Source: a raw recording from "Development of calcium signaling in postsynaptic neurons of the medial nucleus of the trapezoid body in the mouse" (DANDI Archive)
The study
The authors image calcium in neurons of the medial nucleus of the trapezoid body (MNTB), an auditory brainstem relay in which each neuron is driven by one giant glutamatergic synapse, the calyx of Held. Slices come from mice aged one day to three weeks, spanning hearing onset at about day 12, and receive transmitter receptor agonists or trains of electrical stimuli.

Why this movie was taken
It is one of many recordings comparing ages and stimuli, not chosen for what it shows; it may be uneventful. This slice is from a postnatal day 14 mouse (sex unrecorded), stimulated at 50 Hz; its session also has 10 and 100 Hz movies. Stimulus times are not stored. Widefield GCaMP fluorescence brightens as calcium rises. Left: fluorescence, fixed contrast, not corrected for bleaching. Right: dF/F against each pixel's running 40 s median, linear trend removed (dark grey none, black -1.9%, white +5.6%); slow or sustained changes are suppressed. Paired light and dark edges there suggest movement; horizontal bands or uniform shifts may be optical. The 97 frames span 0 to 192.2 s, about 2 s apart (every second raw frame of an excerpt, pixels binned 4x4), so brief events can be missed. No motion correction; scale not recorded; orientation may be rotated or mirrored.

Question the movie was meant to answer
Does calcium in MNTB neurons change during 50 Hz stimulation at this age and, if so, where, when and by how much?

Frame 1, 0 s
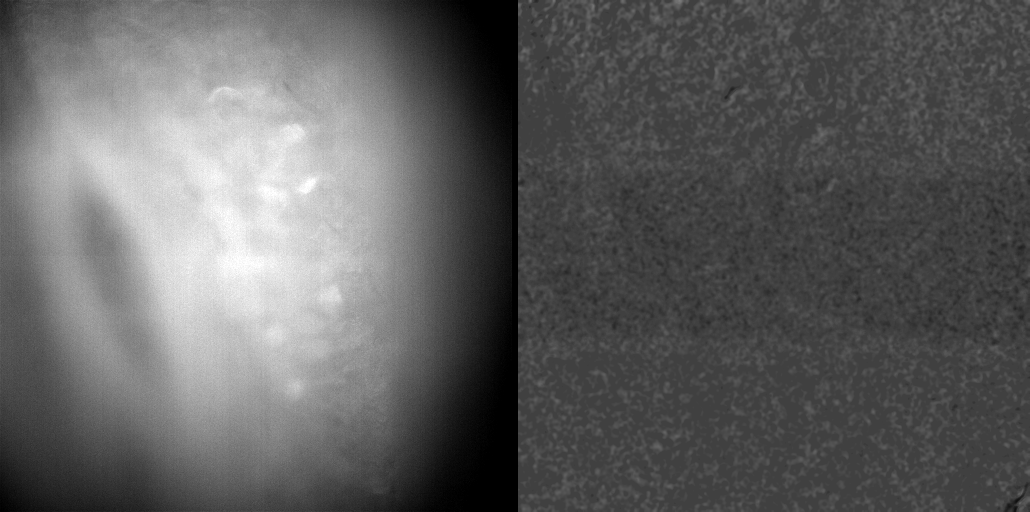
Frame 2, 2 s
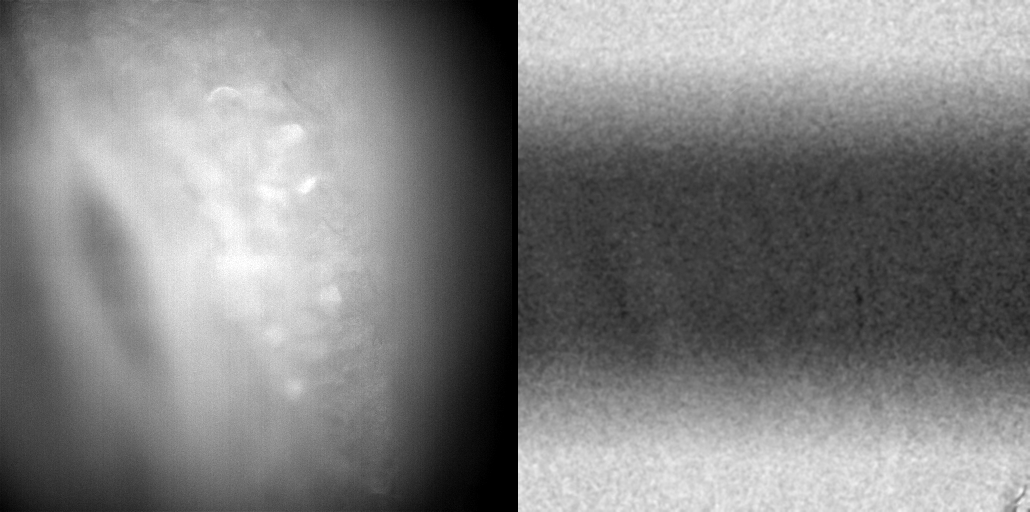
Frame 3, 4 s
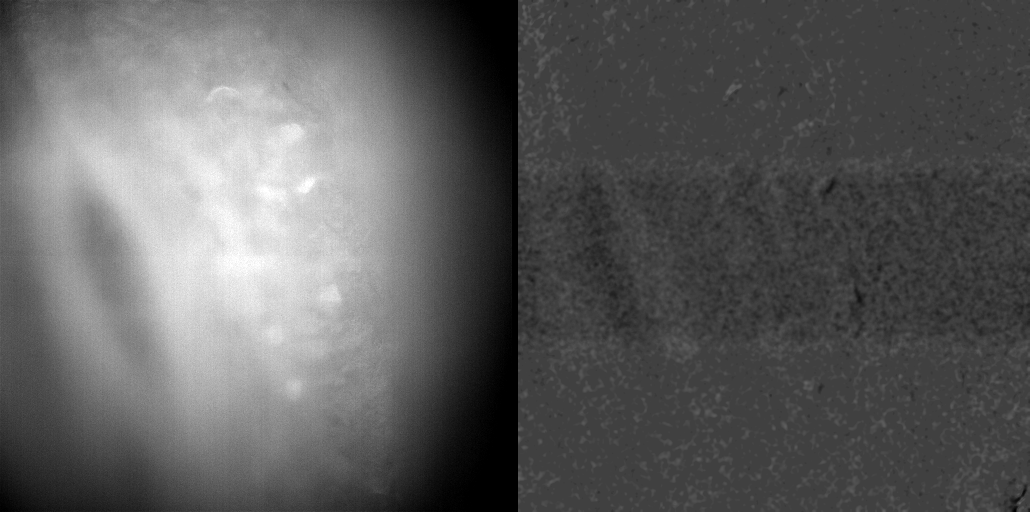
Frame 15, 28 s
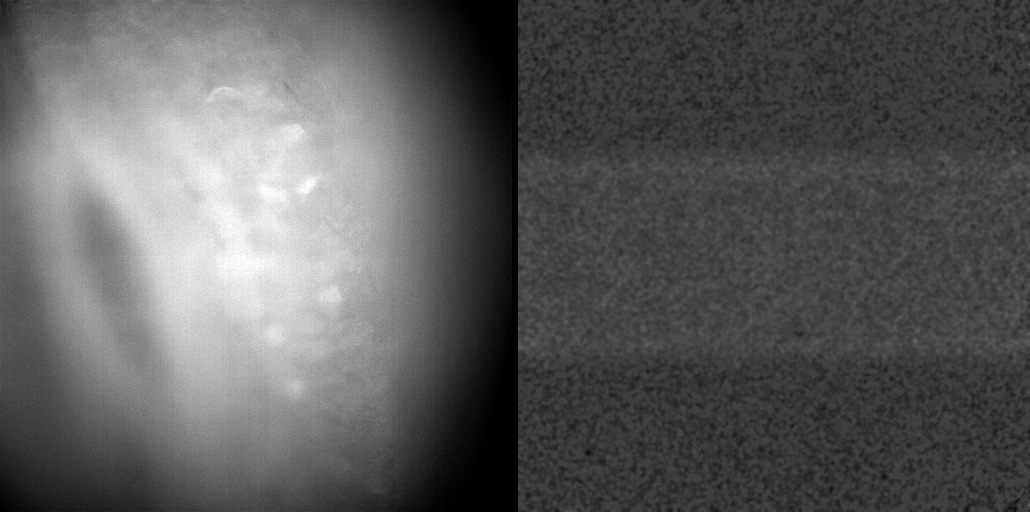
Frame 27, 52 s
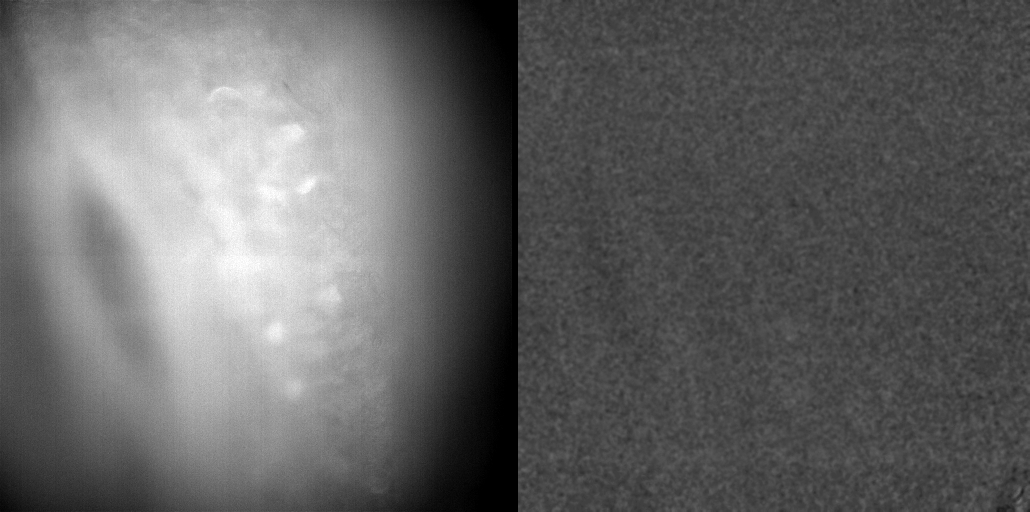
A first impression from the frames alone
One soma brightens slowly and alone, then plateaus. Seen: this soma gained roughly three quarters in fluorescence over its surroundings between 0 and 60 s, fastest at 40 to 48 s, then held level to 76 s while neighbouring somata stayed level or faded slightly. Its area stayed about constant and its brightness centre moved by about a tenth of its width, so simple sharpening or whole-slice drift does not explain it easily. Established: the 40 s running median suppresses slow changes, so dF/F hides nearly all of this. Inference: a slow calcium rise is plausible (damage, sustained depolarisation, store release or failed extrusion). So is a local movement that brings this cell into view. The time course does not look like a response to a brief train.

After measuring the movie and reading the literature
One brainstem neuron brightens slowly and stays bright
In a brain slice from a two-week-old mouse, one nerve cell nearly doubled its calcium-sensor glow over its surroundings within a minute and stayed bright, and a dim cell beside it did so two minutes later; a stressed cell losing control of its calcium is the likeliest but untested cause.

What cannot be tested comes first. There is no second colour, depth stack or viability dye, the stimulus times are unknown, and the session's other two movies were unavailable. None of the five other movies gave a clean repeat. The cause is therefore inferred, and both calcium rise and injury remain unproven.

What is seen is firm. One soma nearly doubled its fluorescence over its surroundings within a minute (1.83-fold, frame noise about 3% of the gain), fastest at 30-46 s, and stayed high to 192 s. In absolute light this is only about 2%, because most light there is out-of-focus glow. Of 54 bright blobs in the field, two rose and stayed up: this cell, and a dim soma 32 pixels away that rose 2.2-fold at 150-175 s. The first reader's "alone" is thus true for the stated window, but not for the whole movie.

The likeliest explanation, at about even odds, is a sustained calcium rise in individual stressed neurons. The two cells change at unrelated times. While the target brightened, the slice barely moved, fitted neighbours stayed within 0.4 pixel, the target did not narrow, and tissue texture kept its contrast.

Several measurements go against it. The added light grows off-centre: its top reaches half-rise about 9 s after its middle, also on unregistered frames, and the centre shifts 2.8 pixels. Fitted neighbours lost 11-13% of their contrast and widened slightly, so a small focus change is possible. The most similar cell in another P14 slice brightened three-fold, but moved 7.6 pixels and sharpened, showing that refocusing can look like this. In three other movies rising and falling blobs were both common. Local movement or swelling therefore keeps about a quarter of the probability, and an overlapping second cell about 15%. A slow front inside the soma is the most novel reading, but it appears in one of two rising cells and widefield overlap can mimic it.

A direct response to the train is unlikely: no shared transient was found here, while the same test found two in the P8 movie.

In the parts read, the source paper averages 8-12 cells and does not describe such cells. The nearest paper opened, PMC11232372, already describes calcium-loaded, GCaMP-filled neurons in injured acute slices. What is left is a time course from two cells in one slice. Such a cell would add a slow component to a start-normalised average. The deciding test is the tdTomato channel this mouse line carries, with a z-stack and a death marker.

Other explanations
(1) Local axial movement, tilt or swelling brings this soma, or an object just above it, into view. About 25%. FOR: centroid shift, off-centre growth, neighbours' loss of contrast, later tissue shift after 90 s, and the look-alike in rec_16244278 that moves and sharpens. AGAINST: constant sigma, still neighbours, flat texture, no dark lobe.
(2) A second cell or thick process at another depth lights up over the target. About 15%. FOR: two fixed shapes, centred at y 330.8 and 327.2, halve the unexplained change, with the upper one starting at about 30-36 s. AGAINST: centres only 4 px apart; one shape already explains 98%; the two-shape split is not unique.
(3) A slow calcium or indicator-filling front inside one soma, about 1 um/s (pixel size inferred from objective and camera). About 7%. FOR: ordered half-times, absent in the second cell. AGAINST: seen in 1 of 2 rising cells; widefield cannot separate it from 1 and 2.
(4) Delayed effect of the 5 s train. About 3%. No common transient, unrelated times; stimulus time unknown and the clip starts at raw frame 31, so not excluded.
(5) Display, banding or bleaching artefact: under 1%; row correction does not change the trace.

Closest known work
PMC11232372 (selected passages opened): nearest. Acute neonatal mouse neocortical slices, GCaMP6s with propidium iodide. Same: calcium-loaded, GCaMP-filled neurons in acute slices, more near the surface and with incubation, not joining stimulus-evoked activity. Differs: neocortex, P8-12, two-photon, death marker; the passages read count filled cells and do not follow one cell's minute-scale transition. Left as new: only a time course, in 2 cells of one MNTB slice, whose cause is untested.
PMC9313431 (abstract only): delayed calcium deregulation in glutamate-treated cortical neurons; same kind of event, different preparation and a strong toxic stimulus.
PMC13679670 (source, opened in part): same tissue and sensor; evoked, averaged responses.
PMC5304411 (abstract only): MNTB firing needs efficient calcium clearance by PMCA2; background only.

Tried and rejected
Whole-slice drift as the cause: shift about 0.3 px or less to 64 s, neighbours still. Simple sharpening: sigma does not shrink. Banding: row correction leaves the trace unchanged. Registration as source of the within-soma delay: it persists on unregistered frames. Stimulus-locked response: none, while the P8 movie gives two.
Withdrawn after the added tests: the repeat in rec_16244278, because that soma moves and sharpens, and the one in rec_16244188, because rising and falling blobs are both common there.
My first gamma conversion was the wrong way round; contrast values were redone. One script failed on a singular fit after printing useful values; the rest was rerun.
Processing: every second raw frame was kept, pixels binned 4x4, the first 30 raw frames dropped, no motion correction. This cannot make one soma rise alone for a minute. Widefield overlap of depths could make the apparent within-soma front.

